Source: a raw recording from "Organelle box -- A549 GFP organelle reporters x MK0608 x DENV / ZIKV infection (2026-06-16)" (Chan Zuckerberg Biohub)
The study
Live human A549 lung adenocarcinoma cells, each well carrying one GFP organelle marker and one mCherry virus reporter, were filmed uninfected or infected with dengue (DENV) or Zika virus, with MK-0608, an inhibitor of viral genome replication, or DMSO vehicle.

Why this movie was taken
It is one field of the DENV plus 30 uM MK-0608 arm (16 fields, one well), for comparison with infected DMSO and uninfected wells; it was not chosen for what it shows. Top left: GFP-G3BP1, a stress granule marker (maximum projection, perhaps not the full cell depth). Top right: label-free phase, one plane. Bottom left: mCherry pAL40, a DENV infection sensor; from general knowledge, not the record, such sensors are anchored in the endoplasmic reticulum and enter the nucleus when cut by viral protease. Bottom right: merge, GFP green, mCherry magenta. Four frames at 0, 6, 12 and 18 h after filming began, itself a few hours after virus addition; dose not given. 0.353 µm per pixel; gamma 0.7, fixed contrast, brightest parts can saturate. No bleaching, drift or focus correction. Cells can move, divide or detach unseen between frames.

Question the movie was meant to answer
In DENV-exposed cells given MK-0608, do the distributions of G3BP1 and the infection sensor change over 18 h, and in which cells?

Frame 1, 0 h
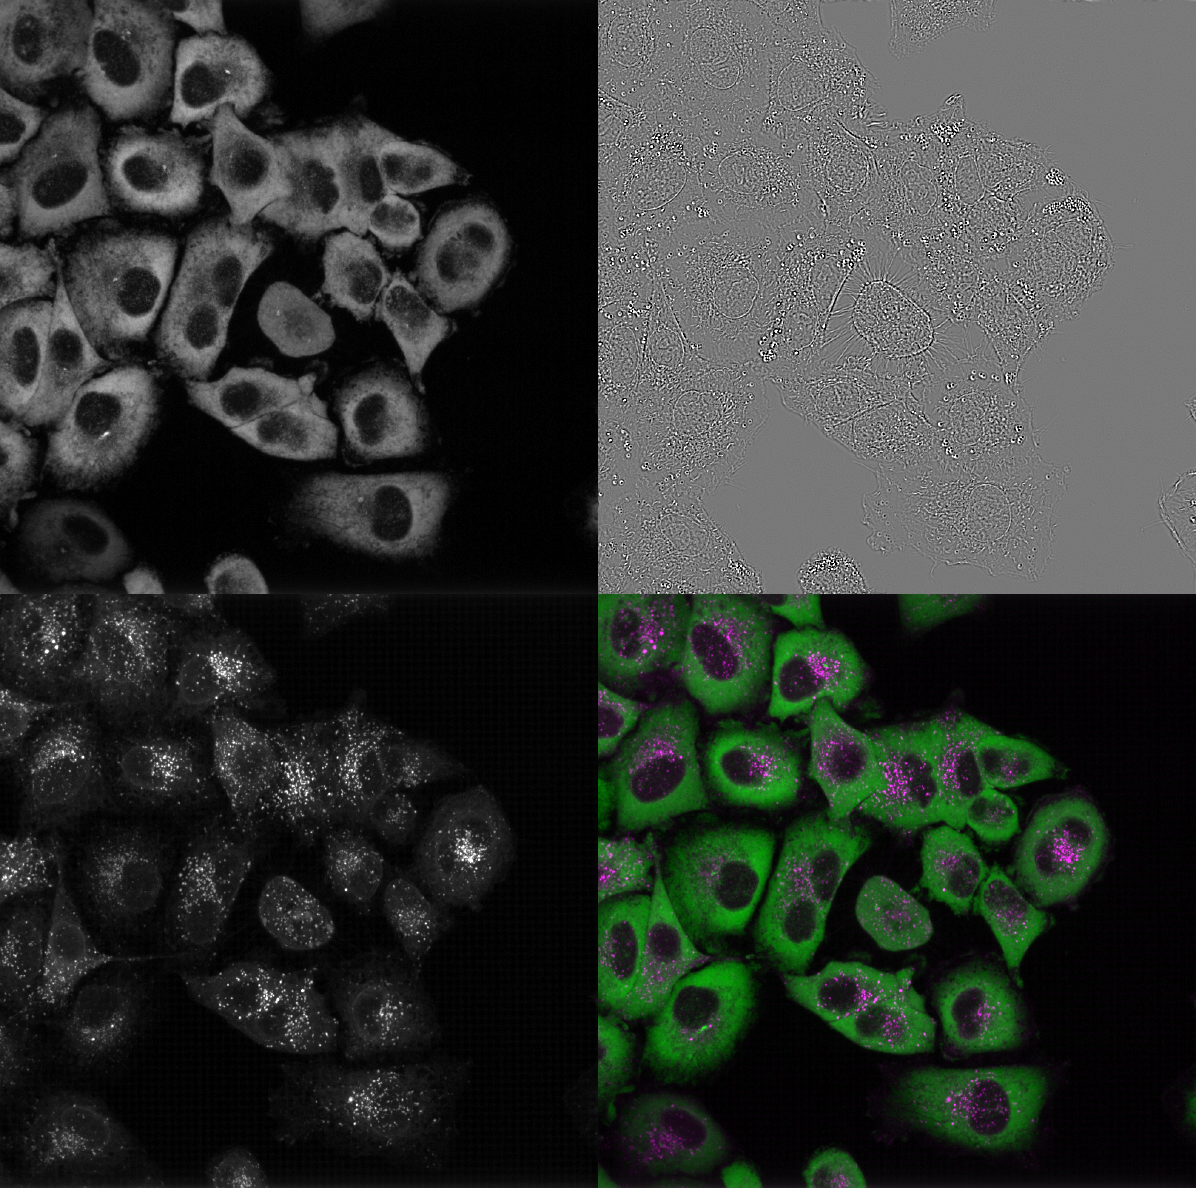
These A549 cells carry two reporters for successive steps of dengue infection. Dengue's RNA genome is translated at the endoplasmic reticulum into a polyprotein, which the viral NS2B-NS3 protease helps cut; NS5 polymerase then copies the genome. MK-0608, a nucleoside analogue, blocks that copying, so entry and a little early translation remain possible while amplification should fail. If protease accumulates, it should release the ER-anchored sensor into the nucleus. G3BP1 reports a different response: when translation initiation stalls, it condenses with untranslated mRNA into stress granules, although in other work flaviviruses often suppress these.

At this point neither response is evident. G3BP1 is spread through the cytoplasm and largely excluded from nuclei, with only rare bright specks near a few nuclei, unlike a field of stress granules. The sensor forms a faint cytoplasmic haze and many puncta, often gathered beside the nucleus, while nuclei stay mostly dark. The puncta are probably mCherry surviving in lysosomes or aggregated sensor, not evidence of cleavage. One central cell has rounded up on retraction fibres and shows no nuclear exclusion of G3BP1, as expected in mitosis after nuclear envelope breakdown, so its mixed signals should not be read as infection.

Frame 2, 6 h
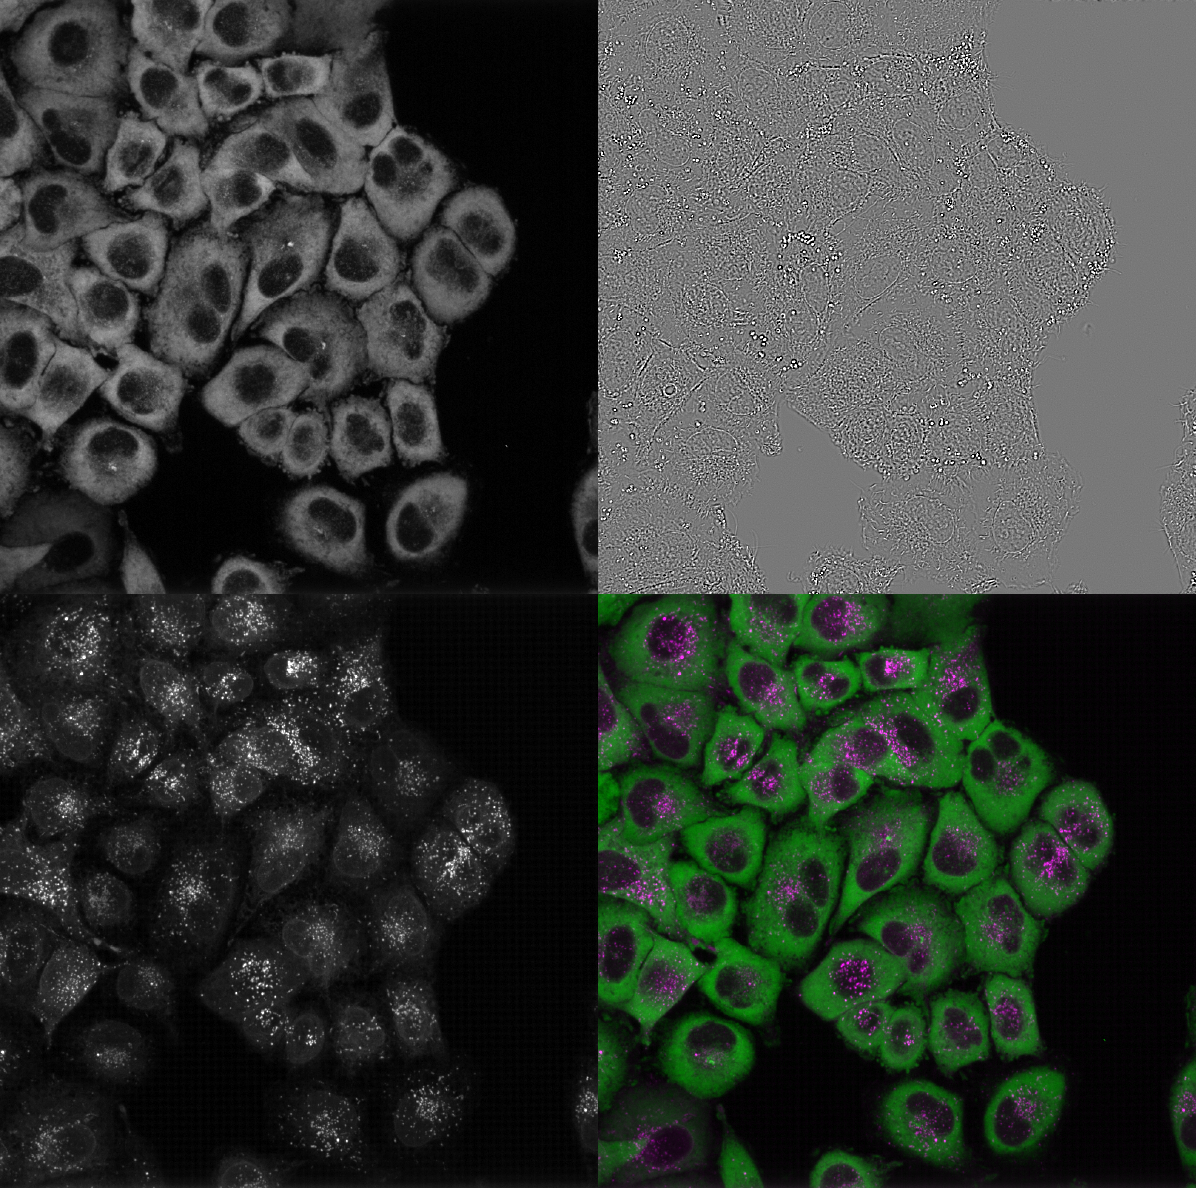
The culture is growing rather than showing an infection or stress response. The cells have closed gaps in their patch, and they now cover about 60% of the field, up from about half. At the right margin and below the patch, neighbouring pairs occupy places held by single large cells at 0 h, probably daughters, although migration could contribute across a 6 h gap. The rounded, mitotic-looking cell is gone and no similar cell remains; it probably divided or respread, but its fate cannot be traced.

G3BP1 remains dispersed in the cytoplasm and excluded from interphase nuclei, with only isolated perinuclear specks, so there is no sign of widespread stress granule assembly. The sensor still lies mainly in puncta clustered around nuclei. Some puncta overlie nuclei, including coarse ones in one lower cell, and a few nuclei carry a faint haze, but none fills evenly and brightly as released sensor should. Uninfected cells look much the same at this time, whereas two fields of infected cells without the drug already contain evenly filled nuclei. It is therefore not simply too early for the sensor to respond, and the quiet nuclei fit protease held low by MK-0608. They could also belong to cells that were never infected.

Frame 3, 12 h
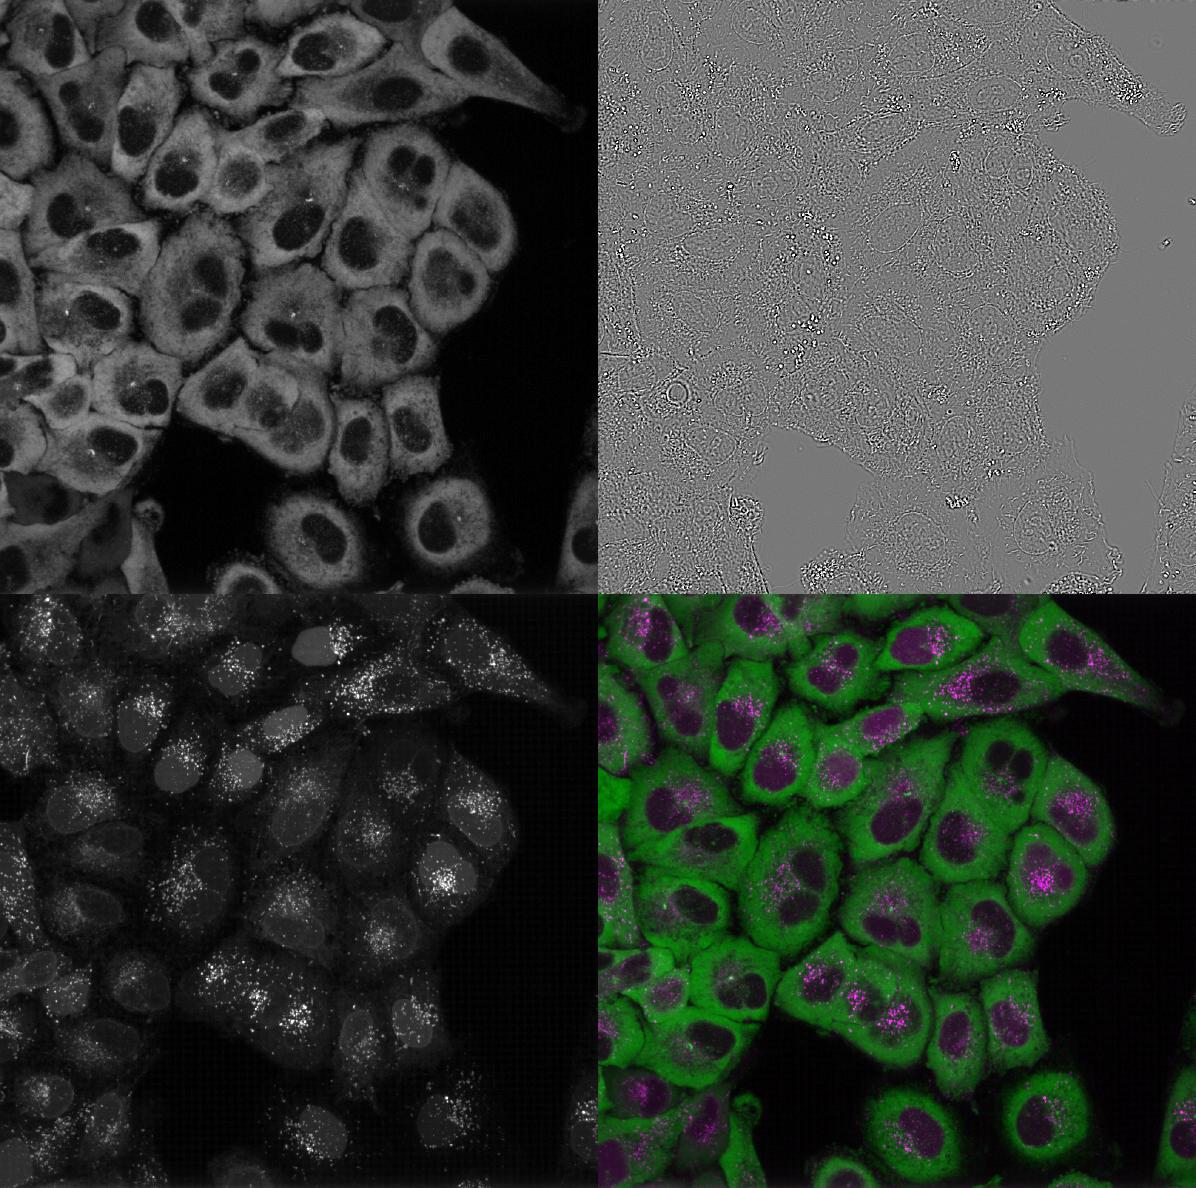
The sensor has begun to build up inside the nuclei of a subset of cells, roughly a quarter, the first change in the direction expected from viral protease. Several cells in the upper patch, one at the right edge and the two isolated cells below now have evenly filled, sharply outlined nuclei, the lower of these still weakly. Many neighbours, including the multinucleate cell near the right edge, keep dark or only faintly hazy nuclei. Such unevenness fits infection of some cells, with protease made from incoming genomes or from replication that MK-0608 did not fully block. Slow leakage or breakdown of the sensor without virus is an unlikely cause, because nuclei in uninfected cells, with or without the drug, stay unfilled at this time. In two infected fields without the drug most nuclei are already filled, so these cells appear to be responding later or less often. Perinuclear puncta persist even where nuclei fill, and uninfected cells carry them too, so they do not track this change.

G3BP1 stays dispersed in cells with filled and dark nuclei alike, with only isolated specks, so nuclear sensor is not accompanied by stress granule assembly. At the upper margin, an elongated cell now extends into open space, so the patch is still spreading.

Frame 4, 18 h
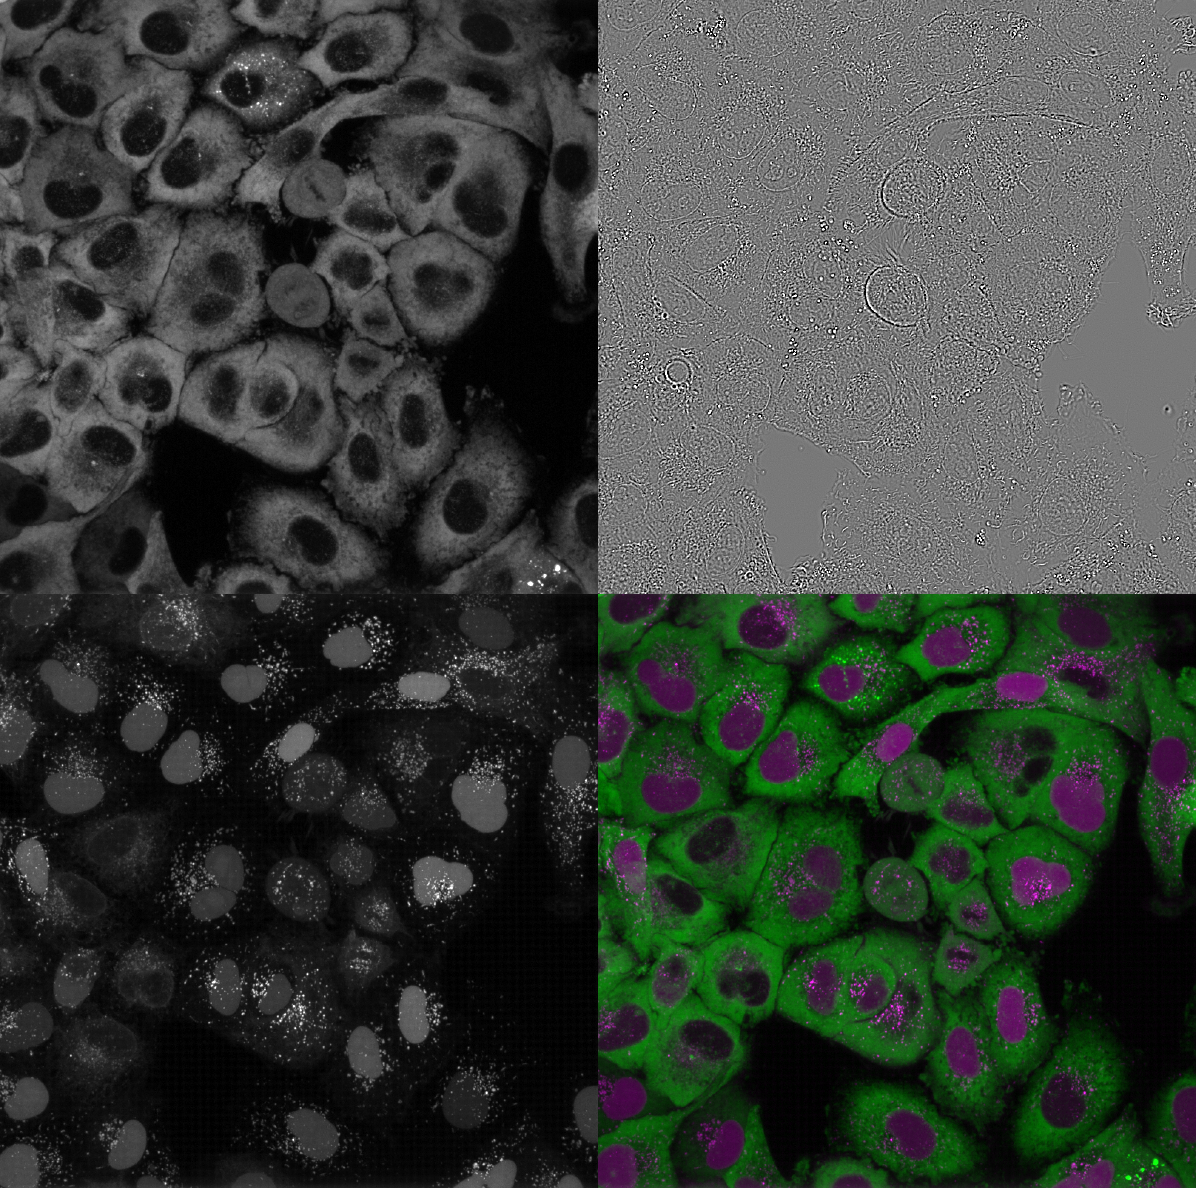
Cleaved-type sensor signal has spread from a subset to most cells, roughly 60%. In the central binucleate cell both nuclei rise about threefold together, and the two neighbours at the patch's lower edge, hazy or partly filled at 12 h, are now strongly filled. As nuclei fill, the cytoplasmic haze around them thins, as expected if sensor leaves the ER for the nucleus. Uninfected cells still show no filling, so protease accumulating despite MK-0608 is the likely cause; infected fields without the drug have gone further, with brighter nuclei. The multinucleate cell, several cells to the left and one at the upper edge stay dark. They keep sensor in a cytoplasmic haze, often with a visible nuclear rim, so theirs seems largely uncleaved rather than merely too faint to see.

G3BP1 has newly condensed in a few cells. One upper cell with a filled nucleus holds many cytoplasmic foci. It is probably the cell with a lobed nucleus seen there at 12 h, already partly filled but without foci, so here cleavage came first. Coarser foci appear in a cell at the lower right corner. These look like stress granules, perhaps from stalled translation after sensing of viral RNA. Similar foci occur earlier and in more cells of infected fields without the drug, but not in the uninfected fields, which makes unrelated stress less likely. Most sensor-positive cells still keep G3BP1 dispersed, so the two responses are not tightly coupled.

Division continues: two cells have rounded up, the upper with a G3BP1-poor bar resembling a metaphase plate, the lower with two separate pale zones, perhaps anaphase. Small neighbours with weakly filled nuclei are probably recent daughters.

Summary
Dengue translates its genome at the endoplasmic reticulum, and its protease should cut the sensor so that mCherry enters the nucleus, as shown for a sensor of this design in other cells (PMC9640912). MK-0608 blocks genome copying and so should limit protease. G3BP1 reports separately whether stalled translation is driving stress granule assembly. At 0 and 6 h, the cells kept G3BP1 dispersed in the cytoplasm. Their sensor lay in haze and perinuclear puncta, and nuclei were mostly dark or faint. By 12 h, roughly a quarter had evenly filled nuclei, and by 18 h roughly 60% did, often strongly, while their cytoplasmic haze thinned. The puncta persisted beside filled nuclei and also occur in uninfected cells, so they are probably not the released pool. Only at 18 h did G3BP1 gather into many foci, in an upper cell with a filled nucleus and in a cell at the lower right corner. The population kept spreading, from about half to three quarters of the field, and probably dividing, with one mitotic-looking cell at 0 h and two at 18 h, so neither infection nor drug visibly stopped growth.

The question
Yes, both distributions change, in different numbers of cells. Sensor fills nuclei in some cells at 12 h and in most by 18 h, but not in the multinucleate cell, several cells to the left or one at the upper edge, which keep it in the cytoplasm. G3BP1 changes in only a few cells, at 18 h; most cells with filled nuclei keep it dispersed. In the upper cell, probably the one seen there at 12 h, nuclear filling came before the foci; most other cells cannot be traced across 6 h gaps. Comparison fields point to the cause. Two uninfected fields, one with the drug, show neither change at any time, which argues against drug-independent sensor breakdown. In two infected DMSO fields some nuclei fill by 6 h and most by 12 h, with more cells forming G3BP1 foci, already at 12 h. A second field of this well matches the movie's sensor timing. MK-0608 therefore appears to delay and weaken the response by about 6 h without abolishing it. Incomplete inhibition and protease made from incoming genomes both remain possible. Only one infected well per treatment was compared, so well-to-well differences in infection are not excluded.

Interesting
1. The central binucleate cell, apparently present throughout, fills both nuclei almost equally, each about threefold between 12 and 18 h. Shared cytoplasmic protease and import could explain this. The pattern is clear, the mechanism inferred. Test: faster imaging of binucleate cells, with a non-cleavable sensor as control.

2. The mitotic-looking cells at 18 h lack a nuclear sensor pool, and their small neighbours, probably daughters, have weak nuclear signal. Envelope breakdown may disperse released sensor and make infected cells score negative. Dispersal is likely, but the history of these cells is unknown. Test: track cells every 10 min with a DNA marker, then stain for viral NS3.

3. In the lower patch at 12 and 18 h, a rounded cell outline lies within or over a larger cell whose nucleus is crescent-shaped. At 18 h the inner nucleus is filled and the outer one dark, so the two probably have separate cytoplasms. This could be one cell engulfing another (entosis) or simple overlap. Confidence is low, because G3BP1 is projected and phase is one plane. Test: confocal stacks with membrane and lysosome markers, comparing its frequency in uninfected wells.

